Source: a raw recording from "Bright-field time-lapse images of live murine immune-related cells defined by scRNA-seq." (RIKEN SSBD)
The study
The depositors filmed single live mouse cells, then isolated them with an automated cell picker and profiled them by single-cell RNA sequencing, which gave each cell its type. One set covers three cell lines (T cell, leukemia, hematopoietic progenitor); the other covers primary blood CD4+ T, CD8+ T and B cells.

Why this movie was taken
It is one of many recordings pairing a cell's appearance over time with its sequencing-defined type, and was not chosen for any event. This cell was typed as the hematopoietic progenitor line; the three lines were apparently imaged as a mixture (inferred from the file name). Greyscale bright field, Nikon Ti2-E inverted microscope, 20x objective, one focal plane; no fluorescent marker, and brightness is optical contrast that depends on focus. 30 frames, 1 min apart, 0 to 29 min. The field is a 32 x 32 µm crop, apparently re-centred on the cell in each frame (inferred), so travel across the dish cannot be read. Frames were enlarged 4x (0.08 µm per pixel as shown) with fixed contrast; none were dropped or averaged. No treatment, stimulus or control is recorded; medium, temperature and substrate are unknown.

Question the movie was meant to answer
What do the outline, internal texture and surroundings of this cell look like over 29 min, and do they change?

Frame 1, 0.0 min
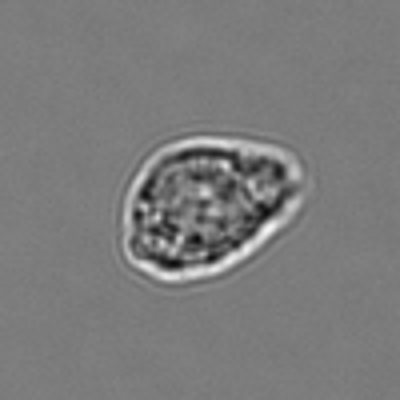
The cell is a single mouse hematopoietic progenitor, a proliferating blood-forming line whose cells generally have a large nucleus and a thin shell of cytoplasm packed with mitochondria, vesicles and granules. Beneath the membrane, an actin-myosin cortex sets its shape: even tension rounds such a cell, while local actin assembly or cortical weakening pushes out a protrusion. In other blood progenitors and leukocytes, these forces can reshape the cell within a minute or so, so one-minute sampling should catch slower remodelling but may miss single blebs or ruffles. With no stimulus recorded, the movie probes spontaneous behaviour.

At the start the cell is already asymmetric, about 15 by 11 µm, with a broad body tapering to a blunt extension at one end, so its cortex is not under uniform tension. That extension could be an advancing protrusion or a trailing uropod; one frame cannot say which. The finer-textured central region, bounded by a faint arc facing the extension, is probably the nucleus. Coarse granules, likely organelles, crowd the opposite end, and some material also fills the extension. The margin is refractile all round except for a small gap at the tip of the extension, where the membrane is probably thinner, ruffled or out of focus. The cell otherwise looks intact, with no obvious blebbing or division furrow. No neighbour touches it, so contact with another cell is not shaping it now.

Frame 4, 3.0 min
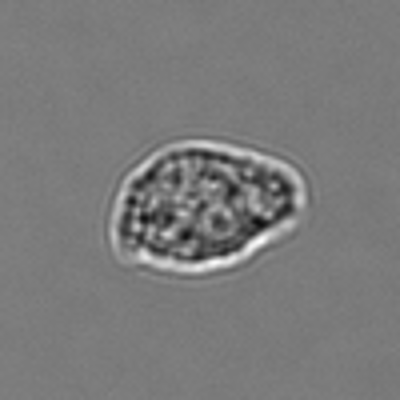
The progenitor holds its polarised form for two minutes, then turns as one body by about 16° between 2 and 3 min, so it is probably only loosely held by the substrate. The organelle pattern turns intact with the outline, which fits rotation of the whole cell better than cytoplasm streaming from the middle to the ends.

Smaller reshaping accompanies the turn. The granule-rich end draws into a sharper corner, already visible at 2 min and jutting further by 3, while the opposite extension becomes broader and blunter and the body narrows hardly at all. Uneven actomyosin tension could do this. A tilt or roll of the cell could explain part of it, since the margin of the extension also sharpens.

Bright granules now stand out in the extension, more likely brought into focus than carried there, given how well the rest of the interior keeps its arrangement. Within the probable nucleus, a ring about 2.5 µm across surrounds a dark centre. A fainter dark spot lay there at 1 and 2 min, so this is more likely an existing nucleolus or an overlying vesicle coming into focus than a new structure. The extension persists, but which end leads remains unresolved.

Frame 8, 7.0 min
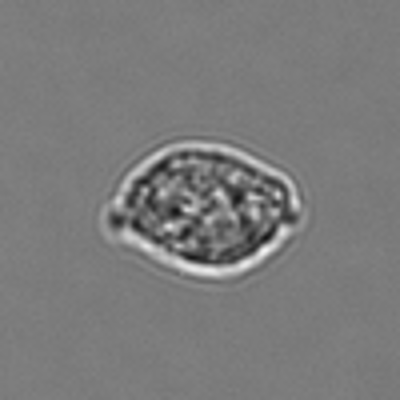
The progenitor gives up its one-ended taper for a nearly symmetrical lemon shape, probably because its cortex pulls in the broad extension while leaving a small protrusion at each pole. The corner of the granule-rich end swells by 5 min into a pale, organelle-poor bulge, then narrows to a knob about 2 µm across. A smaller one forms at the opposite tip from 4 min as the concave flank beside it fills out. The bulge could be a bleb, with cytoplasm pushing through weakened cortex and actomyosin then contracting it. Thin ruffles seen edge-on or retraction tips would look similar.

Both tips swing the same way, so the whole cell probably turns slightly as well as reshaping. The dark notches sit at the poles rather than mid-body, so they do not suggest a division furrow.

The internal ring fades at 4 min and is gone by 5, which weakens the nucleolus reading; a vesicle, or overlapping structures shifting in focus, is likelier. With both ends now active, no leading end is evident.

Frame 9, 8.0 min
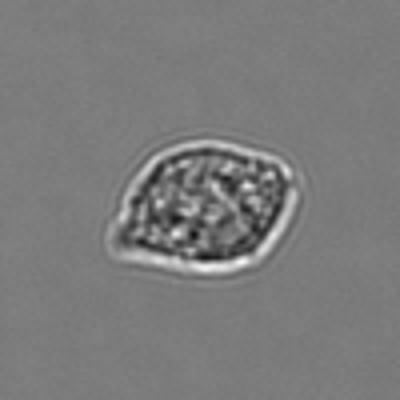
The progenitor loses its pinched polar knobs within a minute but keeps a polarised outline. Probably the cortex at the granule-rich end relaxes and its neck widens, letting the knob merge with the body: it becomes a broad, pale-edged corner continuous with the cytoplasm. The opposite knob flattens to a small break in the margin. The knobs themselves are short-lived, as blebs or ruffles would be, but both sites keep their weak edge and their place relative to the organelles, so these are lasting soft spots on the cell. A change in focus could also soften the tips.

The cell also turns by about 15°, in the opposite sense to its earlier drift, and the organelle pattern turns with it, which supports rotation of the whole body rather than new protrusions alone. A weak or absent hold on the substrate would allow this. The length stays near 15 µm, so there is no sign of swelling or collapse.

A bright ridge, about 4 µm long, sharpens across the probable nucleus. It was fainter at 7 min, so this is likely a nuclear fold or boundary coming into focus, not a new structure.

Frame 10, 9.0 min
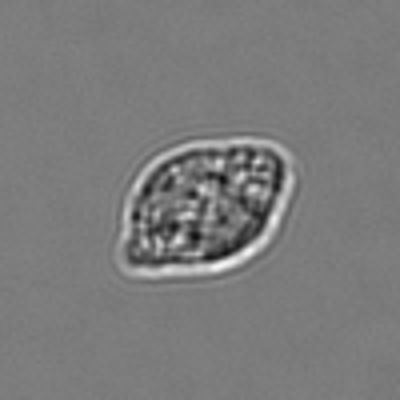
The progenitor turns further and smooths its outline while staying elongated at about 15-16 µm, probably as the cortex evens out its local tension at both poles. The granule-rich corner draws in and gains a continuous, well-defined margin, and the small break at the opposite pole closes. That opposite end broadens and holds several coarse granules, so organelles now occupy both poles.

The long axis swings by roughly another 10-15°. Granules at the two ends move in opposite directions around the centre, and the paired dark spots turn the same way. This strengthens the case for whole-body rotation, probably of a loosely held cell, with only modest reshaping on top.

The ridge across the probable nucleus does not turn with the body: its sharp diagonal line is gone, leaving a shorter, fainter streak at another angle. A stable nuclear fold is therefore less likely than I suggested; overlapping structures shifting in depth or focus fit better.

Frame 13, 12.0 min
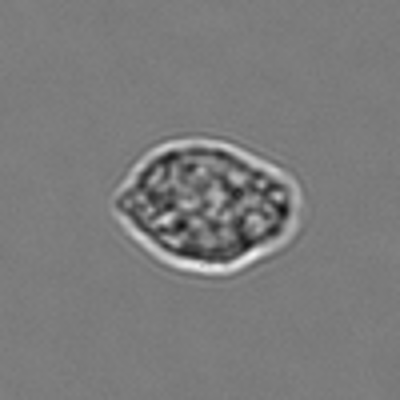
The progenitor pauses, then turns abruptly. Its long axis barely moves from 9 to 11 min, then swings about 34° by 12 min. A rounded body about 2 µm across at the broad pole and a persistent dark spot near the opposite pole turn by similar angles, so most of this is whole-body rotation. It reverses the turn made at 8-9 min and returns the cell close to its 7 min orientation. The cell pivots about its own middle: against the fixed background its centre shifts by less than 1 µm. A tether at one pole would have carried the centre several micrometres, and a steady current would not be expected to turn it back, so a central weak hold, or none, with cortical activity or brief disturbances of the medium, is likelier.

Some reshaping goes with it. One flank of the broad pole starts to flatten by 11 min, and by 12 min both flanks are flat or slightly concave, setting off a blunt cap. The opposite corner sharpens to a point. Local actomyosin contraction beside each pole could do this, although a tilted cell would show a similar profile.

The rounded body becomes distinct at 10 min and keeps its place within the cell as it turns, so it is a real structure, perhaps a large vesicle or vacuole. Granules fill the cap, making a clear bleb unlikely.

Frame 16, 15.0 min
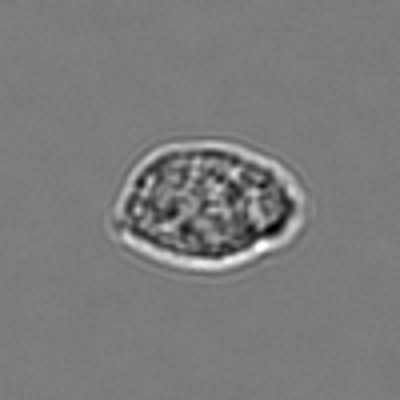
The progenitor stops turning freely and mostly reworks its two poles, probably by small local changes in cortical tension. At 13 min the pointed pole carries a pale nub about 1 µm across, with a weak margin. The nub persists at 14 min, but by 15 min it is only a break in the outline, because the flank beside it has rounded out and filled with bright granules. The nub rises from the same site that carried the larger knob at 5-7 min, judged by the organelles around it. A small bleb or retraction tip would fit, formed repeatedly where the cortex is persistently weak or once held the substrate.

The broad pole narrows, and an indentation persists on one flank, perhaps where actomyosin still pulls. The long axis swings only about 10°, mainly between 13 and 14 min, and length stays near 15 µm.

At 14 min a bright granule with a dark crescent appears near the centre and is gone at 15, when the interior again resembles 13 min more closely than 14. That reversal points to a brief tilt or focus shift rather than organelles rearranging. The rounded body in the broad pole loses its outline over the same minutes and is an irregular patch by 15, so it may be overlapping organelles, or a vesicle leaving focus, rather than a rigid vacuole.

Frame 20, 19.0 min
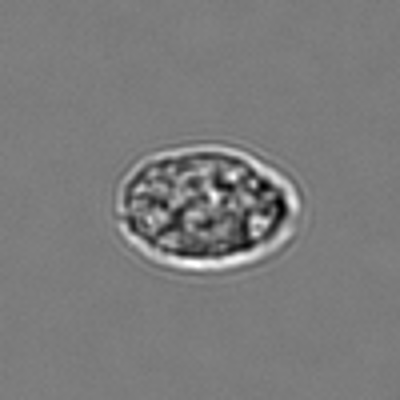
The progenitor settles into a smoother oval, probably as cortical tension evens out around it, and its free turning gives way to slight rocking. The indented flank of the broad pole fills out by 16 min, so any local contraction there was brief. The small break at the opposite pole persists through 18 min, then narrows as that end rounds. The long axis drifts by less than 10° up to 18 min, then swings back about 13° by 19. A dark internal spot and structures at both poles shift with it, so the whole body rocks, perhaps against a weak attachment. Its length falls only slightly, to 14-15 µm, while its projected area is now about a tenth below that at the start. That may be slow rounding into depth or a slight tilt; it need not mean a loss of volume.

A pale pocket stays in the broad pole, where the rounded body lay, becoming a sharp-edged wedge and then a compact patch. That suggests a lasting vesicle cluster or organelle-poor cytoplasm more than one rigid vacuole. Toward the other pole, an oblique dark cleft sharpens at 17-18 min and softens by 19. It lies where a compact dark spot had held its place among the organelles until 16 min, so it is probably that structure, or its surroundings, at another focal depth rather than a new nuclear edge.

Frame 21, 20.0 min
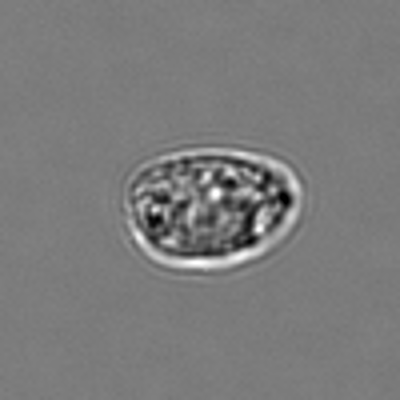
The progenitor probably tilts or rolls in depth while barely turning in the image plane. Within this minute the arrangement of its interior changes more than at any earlier step, although the in-plane turn is only about 3°. The flattened shoulder beside the broad pole becomes convex, giving an egg-shaped outline about 14 µm long, and the small break at the opposite pole gives way to a long faint stretch of margin, as if that end had moved out of focus. Local relaxation of the cortex, with cytoplasm filling in behind it, could also round the shoulder. It would not by itself explain the faint margin and the changed interior.

The pale pocket and a bright central granule nevertheless stay close to their previous places, so any roll is modest. The oblique dark cleft loses its continuity, which favours a transient gap between organelles, or a change in focal level, over a stable nuclear edge. A compact dark patch appears near the opposite pole, and the pale pocket lengthens along the broad pole's flank with a bright granule at one end. This changing shape supports a vesicle cluster or organelle-poor cytoplasm over a rigid vacuole. Organelle movement and a small roll remain hard to separate in one focal plane.

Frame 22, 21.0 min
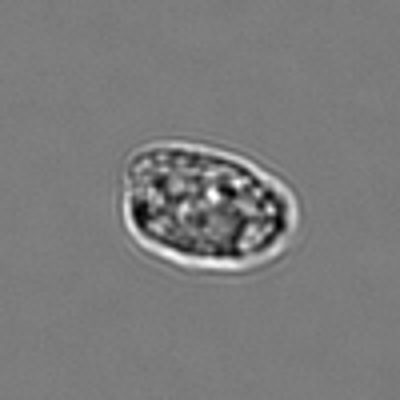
The progenitor turns again and loses its smooth egg shape, so the rounding at 20 min was a brief pause rather than a settled state. Dark patches near the two poles shift in opposite directions around an almost stationary central granule, giving about 18° of whole-body rotation, probably on a weak attachment.

Rotation alone cannot explain the outline. At the pocket-bearing pole, the flank opposite the pocket flattens to slightly concave, and that pole, called broad until now, is narrower than the other one, which bulges into a shoulder with a small indentation and a weak margin below it. Local cortical contraction at one end, pushing cytoplasm into a softer cortex at the other, would do this; a roll could mimic it. Length stays near 14 µm.

The pale pocket widens again into a wedge, its straight dark edge bordering a finer-textured area, possibly nucleus. Its bright granule dims, and the opposite dark patch now lies nearer the margin, so organelle movement or a focus shift adds to the turn.

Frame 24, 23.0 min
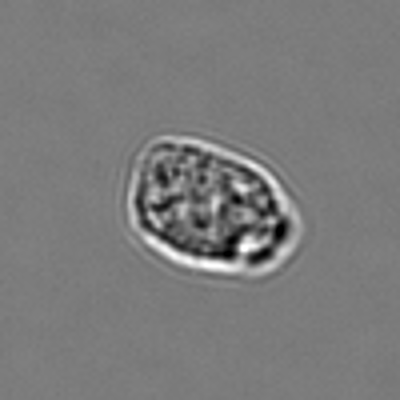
The progenitor holds its lopsided shape through 22 min, then turns and reshapes together within the next minute. Its interior swings about 12° as a unit, probably on a weak attachment, continuing the sense of the turn at 21 min. Beyond that turn, the slightly concave flank across from the pocket becomes a convex shoulder, probably as the contracted cortex there relaxes and cytoplasm refills it, so that contraction lasted only a minute or two. The pole beyond it tightens into a blunt corner. At the opposite end, the margin is patchy at 22 min and continuous but still faint by 23, and the bulging shoulder flattens, as if the cortex there regains tension. Length stays near 14 µm. A roll could still contribute to these changes of outline.

The pale pocket shrinks to a compact, very bright patch against its own flank, opposite the new shoulder, and the dark rim beside it splits. Vesicles may be clustering near the membrane, or lifting into focus; fusion or release cannot be seen. The bright central granule fades to a thin streak, while a dark spot in the finer-textured region persists, making it a tentative nucleolus candidate.

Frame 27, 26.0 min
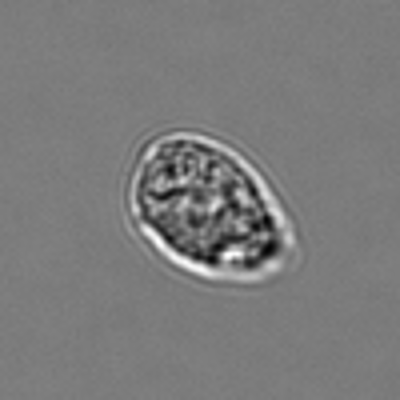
The progenitor again reshapes first and turns afterwards. Through 24 min it keeps its convex shoulder at the pocket-bearing pole, on the flank across from the pocket, with a small step in the margin there. By 25 min that flank is flat to slightly concave and the pole tapers, while internal landmarks hardly rotate. Local cortical contraction probably recurs here, although a roll could give the same profile. Between 25 and 26 min, dark structures near both poles swing about 14° around the centre, so the whole body turns, probably on a weak attachment. The opposite end rounds into a dome, and the tapered pole's margin becomes patchy, perhaps from small ruffles or a focus shift.

The bright pocket stays against its own flank, opposite the one that contracts, but changes outline, supporting a pliable vesicle cluster. Near the dome, a dark streak shrinks to a spot at 24-25 min and reappears as a curved line, suggesting one structure changing depth or tilt rather than being dismantled and rebuilt. The tentative nucleolus persists but softens.

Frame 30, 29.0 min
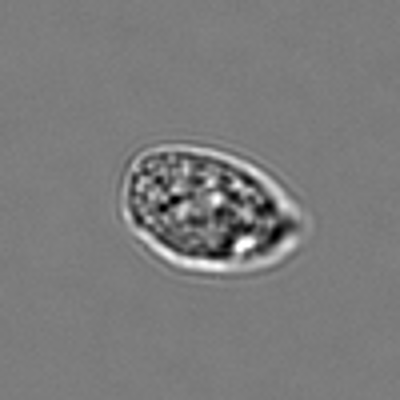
The progenitor again pauses and then moves abruptly: it nearly holds its shape and angle through 27 min, shifts slightly by 28, then turns about 13° by 29, back against the sense of its turn at 26 min. The bright pocket and the streak near the domed pole turn in the same sense, so the whole body rotates, probably on a weak attachment, and the hold or force that turns it does not favour one direction. The cell also slims slightly, its tapered pole draws to a point and its length grows by roughly 1 µm, to about 15 µm. Local cortical contraction could do this, as could a roll.

At that pole, a dark wedge lengthens from 27 min and reaches a gap in the bright margin by 29. A small fold, ruffle or retraction tip leaving focus is likelier than rupture, since the cell neither swells nor collapses.

The pocket condenses into a brighter patch, and the streak breaks into spots. A bright central granule stands out again at 28-29 min in the place it held at 20-21 min, which suggests a stable structure passing in and out of focus. The tentative nucleolus blurs into a diffuse patch from 28 min, weakening that reading. The cell ends intact and polarised, still without a clear leading end or sign of division.

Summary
This single mouse hematopoietic progenitor stays almost in place, turning back and forth and reworking its two poles while its interior largely keeps its arrangement. Its shape probably reflects actomyosin pulling unevenly on the cortex while cytoplasm fills the yielding regions; neither was labelled. It began tapered, about 15 by 11 µm (0 min), and became lemon-shaped with a small knob at each pole by 7 min. The knobs were largely absorbed by 8 min, and a smaller nub rose at one of the same sites at 13-14 min. The outline became a smooth oval by 16-19 min. Flattening and refilling near one pole then alternated from 21 to 25 min, and the cell ended tapered at 29 min. Between pauses it turned bodily, most clearly at 3, 8-9, 12, 19, 21, 23, 26 and 29 min. The turns at 8-9 and 29 min ran against the others. The organelle pattern turned with the cell and stayed recognisable through 18 min. It changed most between 19 and 20 min, probably with a tilt or roll. Length stayed within about 13-16 µm, and projected area was about a tenth smaller after 19 min. Division, lysis and swelling were not seen, and no leading end could be assigned.

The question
The movie answers this partly. The outline clearly changes: the cell is tapered at 0 min, knobbed at 7, oval at 15-19, lopsided at 21 and tapered again at 29, although it remains elongated and intact. Its granular texture persists. Several features that seem to come and go do so at fixed places within the cell, such as a bright central granule at 14, 19-21 and 28-29 min, so focus or tilt explains much of the apparent rearrangement. A pale pocket at one pole is the clearest lasting change: a wedge at 21 min and a compact bright patch from 23. The surroundings look empty throughout, with no neighbouring cell in the crop. The faint fixed background moves behind the cell by no more than about 1 µm per minute and about 3 µm in all, so this cell hardly migrated, assuming the microscope stage held its position. Another progenitor of the line shifted several micrometres in most minutes. One focal plane cannot fully separate reshaping from roll, and one untreated cell cannot show what is typical of the progenitor type.

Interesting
First, the cell turns in bursts and in both directions, by up to about 34° in a minute, for a net swing of roughly 50°. Rotation is well supported; its cause is unknown. It pivots about its own middle with little travel, which argues against a tether at one pole, and the reversals argue against a steady current. A weak central attachment moved by cortical forces, or brief disturbances of the medium, remain possible. Inert beads beside the cell would reveal flow, and changing substrate adhesion or inhibiting myosin would test the others.

Second, the two poles are lasting sites. Followed turn by turn, the pole that tapers at 29 min is the one extended at the start, and the opposite pole keeps a weak spot in its margin from about 3 to 19 min, where the knob and later the nub formed. I am fairly confident of the identity of the poles and less sure what marks them, since a roll could change the profile. A stable polarity axis or an old adhesion site would fit. Imaging actin, myosin and a uropod marker in three dimensions would test it.

Third, the pocket persists for over ten minutes, where a rounded body lay at 10-13 min, and brightens at about 23 min. I am moderately sure it is one structure, but not what it is: clustered vesicles, lipid droplets or cytoplasm lensing light. Z-stacks with lysosome and lipid dyes would distinguish these.

